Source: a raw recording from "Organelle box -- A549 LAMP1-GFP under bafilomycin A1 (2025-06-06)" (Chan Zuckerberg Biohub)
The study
Live A549 human lung adenocarcinoma cells, endogenously GFP-tagged at LAMP1 (a lysosome marker), were given bafilomycin A1 (5 or 50 nM), which blocks lysosomal acidification, or the vehicle DMSO, about 3 h or 20 h before imaging on a spinning-disk confocal. There are six conditions, one well each, with nine fields per condition.

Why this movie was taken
It is one field of well 02, uninfected cells given 5 nM bafilomycin A1 20 h before the first frame. The collection allows comparison across dose and treatment time; this field was not chosen for what it shows. Top left: LAMP1-GFP. Top right: brightfield, one plane. Bottom left: nuclear stain. Bottom right: merge, GFP green, nuclei magenta. 0.349 µm per pixel. Only 4 frames, at 20, 21.65, 22.65 and 23.65 h after treatment, so cells can move, divide or detach unseen between frames, and there is no pre-treatment frame. GFP is a maximum projection that may not span the whole cell depth. Fluorescence is reduced in size and shown at fixed contrast with gamma 0.7; the brightest parts can saturate. Bleaching, drift and focus are uncorrected. Fields of one well may overlap and are not independent replicates.

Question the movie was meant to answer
What are the distribution, size and brightness of LAMP1-GFP structures, and the state of the cells, 20 to 24 h after 5 nM bafilomycin A1, and do they change between frames?

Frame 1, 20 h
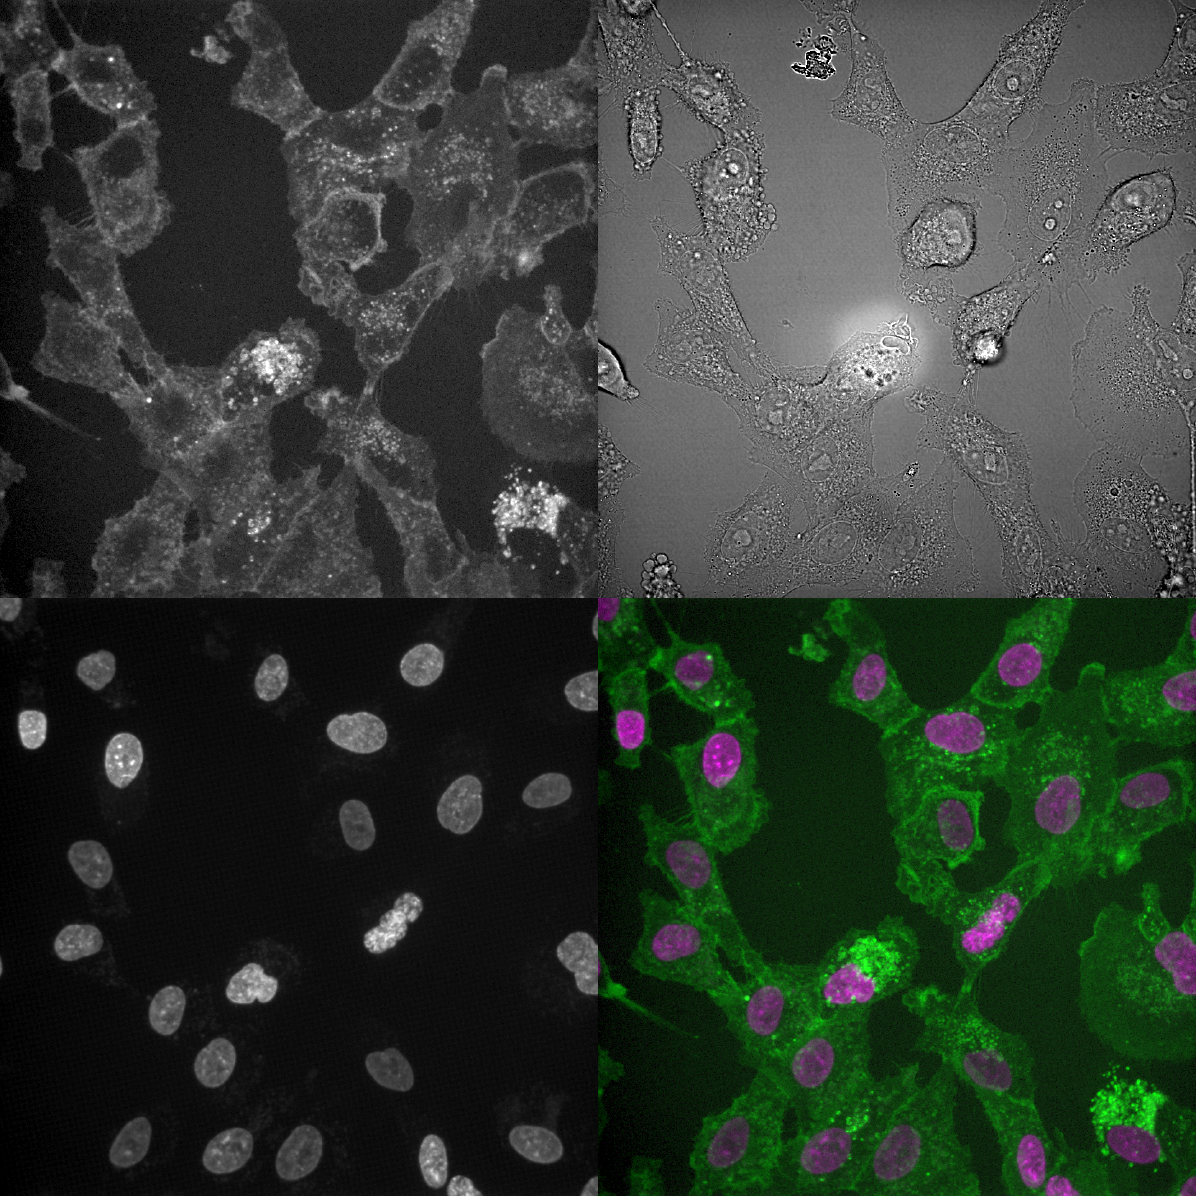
These A549 lung adenocarcinoma cells carry GFP on LAMP1, a glycoprotein of the membrane of lysosomes and late endosomes. Normally the V-ATPase pumps protons into these organelles so that their hydrolases can digest endocytosed and autophagic cargo. Bafilomycin A1 blocks the pump, so undigested material can build up; LAMP1-GFP reports where the membrane is, not its pH.

After 20 h at 5 nM most cells remain attached and spread, with smooth oval nuclei, but their lysosomes are dispersed: small faint LAMP1 puncta are scattered through the cell over a haze that also traces cell edges and intercellular fibres, probably plasma membrane. Vehicle cells of the same age instead gather brighter puncta beside the nucleus; the brightest puncta of a typical cell spread over about 12 µm here and 8 µm there. A 50 nM, 20 h field looks dispersed too, while a 5 nM, 3 h field still looks like vehicle. Prolonged pump block therefore probably moves lysosomes outward and leaves more LAMP1 at the surface, though each condition is a single well. In other cells perinuclear lysosomes are the more acidic ones [PMC12864862], so position and acidity may be linked.

Two cells are exceptions, with dense perinuclear LAMP1 masses about twice as bright as the other cells' puncta. Both contain dark bodies in brightfield, and the central one has an indented nucleus. Vehicle wells contain a few comparably loaded cells, so a heavy load does not require the drug. A spindle-shaped neighbour has a bright, lobed nucleus and a refractile body against it. Early death is possible, but lobed nuclei also occur in vehicle cells, so faulty division in this cancer line is at least as likely.

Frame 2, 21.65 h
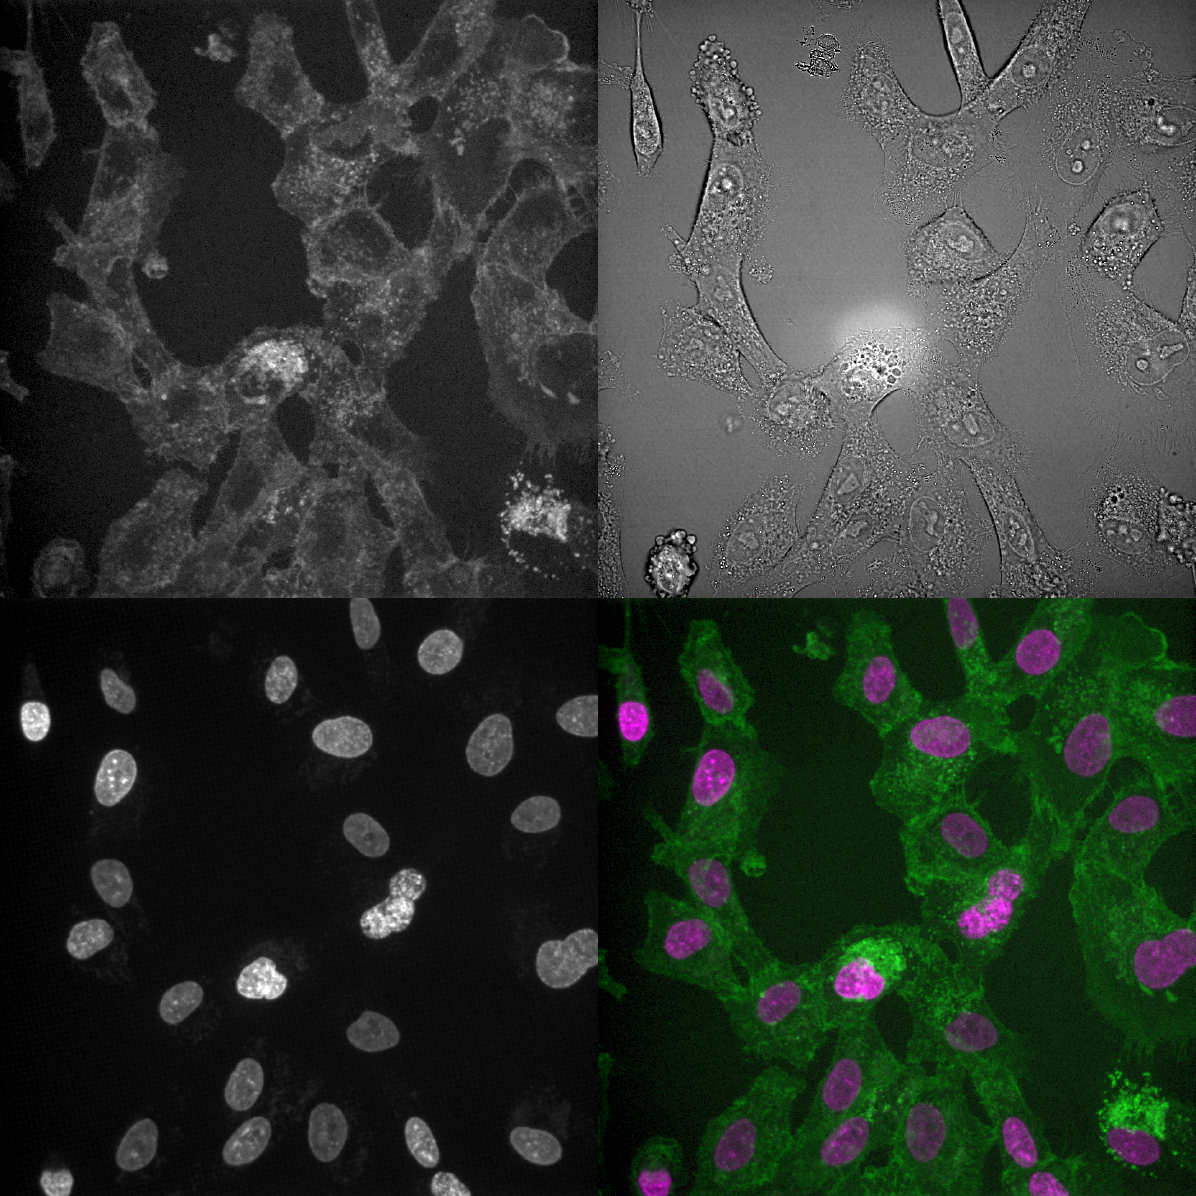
The cells stay alive and motile through this interval, and dense perinuclear LAMP1 stays confined to the same two. Neighbours extend, shift and re-form contacts, and a slender cell enters from the top edge, so 5 nM bafilomycin has not stopped migration. Blebbing moves between cells: the far-left cell loses its bumpy surface and stretches a long process, while the upper-left cell beside it becomes covered in blebs. A rounded, blebbing cell with a bright nucleus at the lower left edge may be dying or only loosely attached.

The spindle-shaped cell is probably not dying: it has flattened and spread, with granular or vacuolated cytoplasm and scattered LAMP1 puncta, and the refractile body is gone. Its nucleus keeps its textured lobes and spreads with the cell, its projected area growing by roughly a third. A dying nucleus would be expected to shrink or fragment, so a misshapen nucleus from an earlier faulty division is likelier.

The central LAMP1-dense cell now shows more distinct round vacuoles, the largest about 3 µm across, within and at the edge of the LAMP1 mass, consistent with swollen endolysosomes. Its indented nucleus is about a third brighter but no smaller, so the change is more likely stain uptake than condensation. The lower-right dense cell, which showed one conspicuous dark body before, now shows three.

LAMP1-GFP is dimmer throughout, in the two dense cells as much as in the others' puncta. Vehicle cells dim over the same interval, so bleaching is the likelier cause and lysosome loss cannot be read from it.

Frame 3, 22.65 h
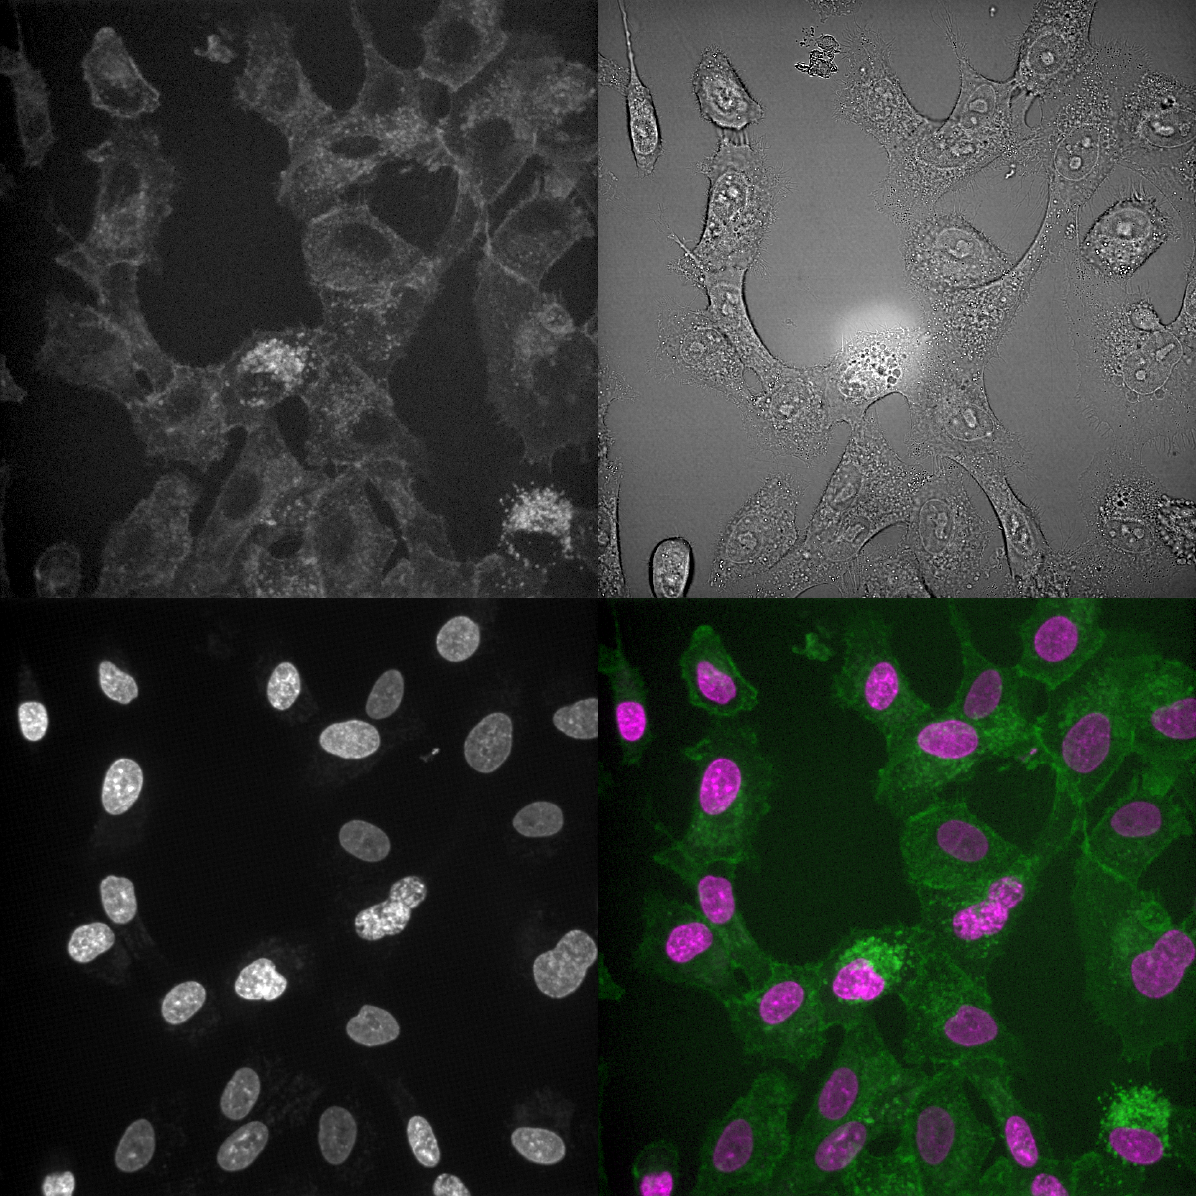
The cells keep remodelling their shape and contacts, while dense perinuclear LAMP1 stays with the same two cells. The slender cell that entered at the top has moved in beside its neighbours and broadened, its nucleus advancing about 26 µm in the hour. The upper-left cell has lost the blebs along its margin and contracted away from the cell below, leaving thin strands that are probably retraction fibres. These changes require working actin and adhesions, so most cells here are not failing.

The lower-left rounded cell has also lost its blebs and is now smooth, so reversible cortical blebbing is likelier than death, though it has not spread. Vehicle cells also bleb and become smooth again, so this behaviour does not need the drug. The lobed nucleus keeps its lobes and area without fragmenting, again favouring a stable misshapen nucleus over apoptosis.

The central cell keeps its vacuoles and LAMP1 mass, as expected if swollen endolysosomes are not being cleared. Elsewhere LAMP1 remains dispersed in small puncta, and no further cell gathers a dense mass.

Many nuclei across the field, not one group of cells, now take on a brighter, more speckled stain, some nearly doubling. Nuclei in vehicle wells brighten in the same way, so this is probably continued dye uptake rather than a chromatin response to bafilomycin.

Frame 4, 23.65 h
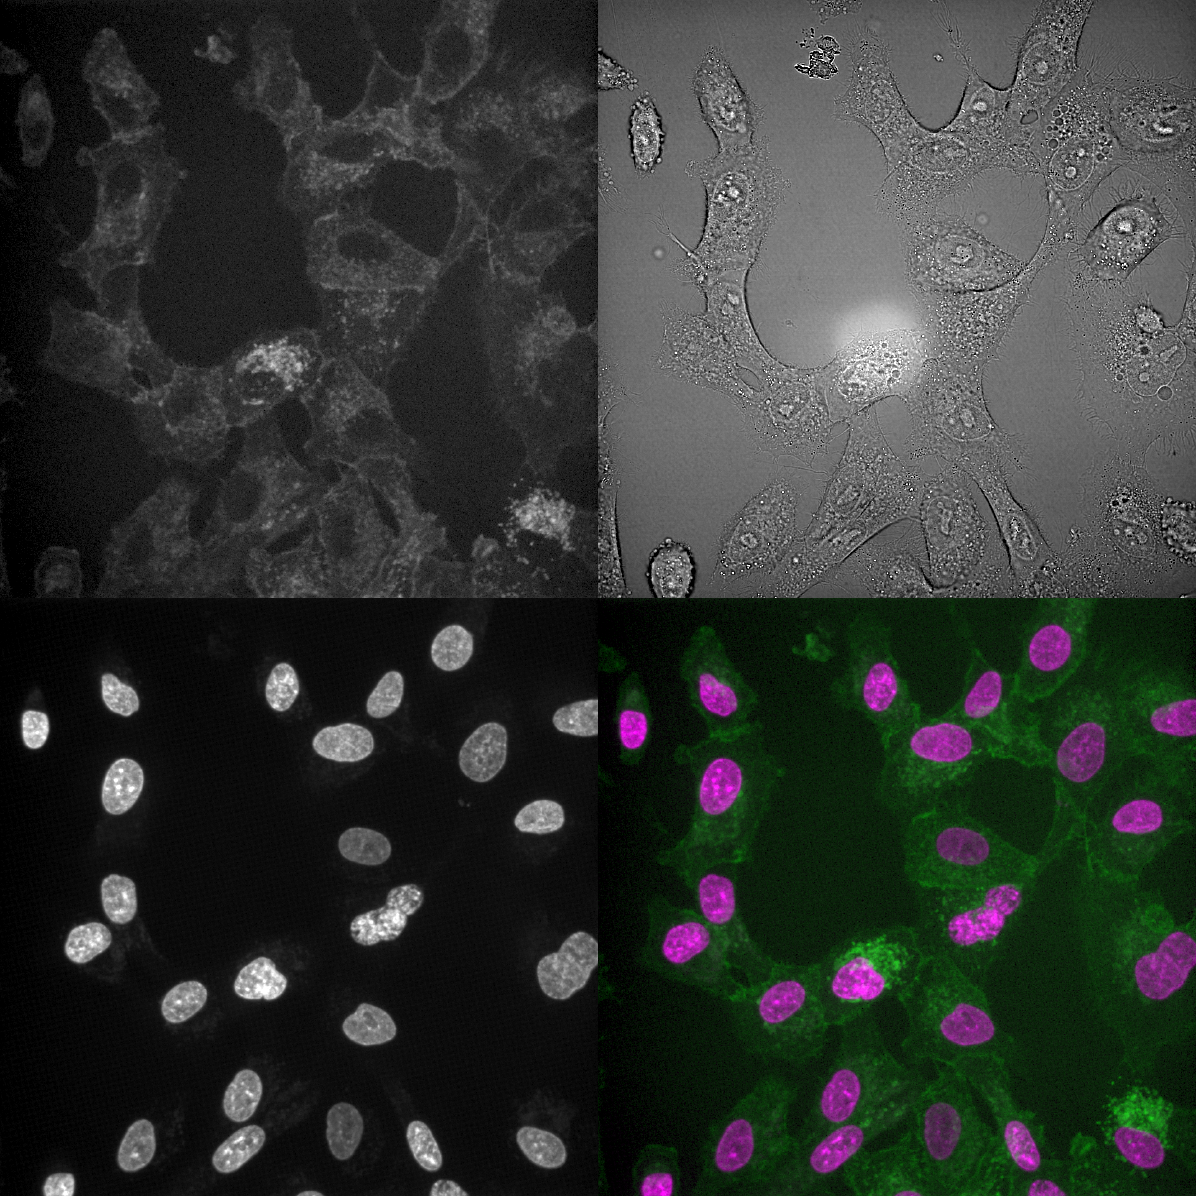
Swollen compartments now appear outside the two LAMP1-dense cells. An upper-right cell that was finely granular an hour ago has a crowd of round, clear vacuoles beside its nucleus, up to about 3 µm across, and the cell with the two-lobed nucleus at the right edge also shows larger ones. Neither gains a matching LAMP1 mass or clear LAMP1 rims, so these may be swollen earlier endosomes or macropinosomes, although faint LAMP1 on their membranes could be missed. A focus shift within these cells could also have brought existing vacuoles into view. A vehicle-treated cell with a lobed nucleus also has a crowd of such vacuoles at its last time point, so they need not be a bafilomycin effect. In several other settings a working V-ATPase is needed for vacuoles to form, and bafilomycin prevents them [PMC3146493]; an exception is the delayed vacuolation that follows hypotonic stress [PMC11599563].

The central cell may have flattened: the contrast along its lower margin has weakened and many small dark vacuoles are less distinct, while some larger ones and the LAMP1 mass persist. Vacuole visibility and LAMP1 load thus do not track each other closely.

Adhesion and cortex remain dynamic. The upper-left cell extends back to the neighbour below, while the slender cell at the far left withdraws its long process and becomes bumpy-edged. The lower-left rounded cell blebs again, supporting reversible blebbing. Its nucleus and the lobed nucleus stay intact. LAMP1 dims further in dense and ordinary cells alike, as bleaching would produce.

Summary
Lysosomes digest cargo while the V-ATPase keeps them acidic, and bafilomycin A1 blocks this pump. LAMP1-GFP marks the lysosomal membrane, not its pH. At 20 h most of these A549 cells are attached and spread, with small dispersed LAMP1 puncta over a diffuse and edge signal, whereas vehicle cells gather brighter puncta beside the nucleus. Two cells hold dense perinuclear LAMP1 masses, which persist through 23.65 h. By 21.65 h a spindle-shaped cell with a bright lobed nucleus has spread, its nucleus spreading with it and staying intact to the end, which argues against early death. Neighbours keep making and breaking contacts, and a slender cell enters by 21.65 h and settles by 22.65 h. A rounded cell at the lower left blebs, smooths and blebs again. At 23.65 h clear vacuoles crowd one upper-right cell that was finely granular an hour earlier. LAMP1-GFP dims and the nuclear stain brightens; both happen in vehicle wells too. I saw no clear death or division.

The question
All four frames show small, scattered LAMP1 puncta in most cells and large, bright, perinuclear clusters in two, with no spread of that state. At 20 h the brightest puncta of a typical cell spread over about 12 µm, against about 8 µm in vehicle of the same age, and puncta carry about 10% of the LAMP1 signal against 16%. A second field of this well and a 50 nM, 20 h field agree, while 5 nM for 3 h resembles vehicle. This links dispersal to long treatment, but with one well per condition it is not proof. Individual compartments inside the clusters are not resolved well enough to size. Between frames the peak signal falls by about 40% in dense cells and nearly as much in the others; vehicle cells dim too, so this is probably bleaching, not LAMP1 loss. Most cells remain attached, with intact nuclei and changing shapes. In a vehicle field most cells round up and bleb by the third frame, so imaging or culture stress may affect late frames, and blebbing and vacuoles cannot be credited to bafilomycin. Block of acidification is not reported by this marker.

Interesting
1. Lysosomes disperse and surface-like LAMP1 is prominent after 20 h at either dose, yet two cells here keep dense perinuclear masses. In PC-3 prostate cancer cells nanomolar V-ATPase inhibitors instead increased LAMP1 compartments [PMC5703614]. The two cells may have escaped the effect, taken up more cargo, or been loaded before treatment; vehicle wells contain a few comparably loaded cells. The difference in pattern is clear, its cause is not. Follow cells from before dosing in replicate wells, with a pH probe, surface LAMP1 staining and a perinuclear marker, alongside DMSO.

2. Vacuoles without a matching LAMP1 increase appear in the upper-right cell between 22.65 and 23.65 h. They could be macropinosomes or swollen early endosomes, and a vehicle cell shows similar ones. I am fairly confident of the appearance, less so of new formation, since focus may have shifted. Image z-stacks every few minutes with fluid-phase dextran, Rab5 and Rab7, and vary the light dose.

3. The bright, lobed nucleus keeps its lobes for over 3.5 h while its cell spreads, and its area grows by about a third between 20 and 21.65 h. Lobed nuclei also occur in vehicle wells, so it more likely records faulty mitosis in this line than apoptosis or a drug effect. Follow cells through division with a histone reporter, stain for lamin and caspase activity, and compare the frequency with DMSO.

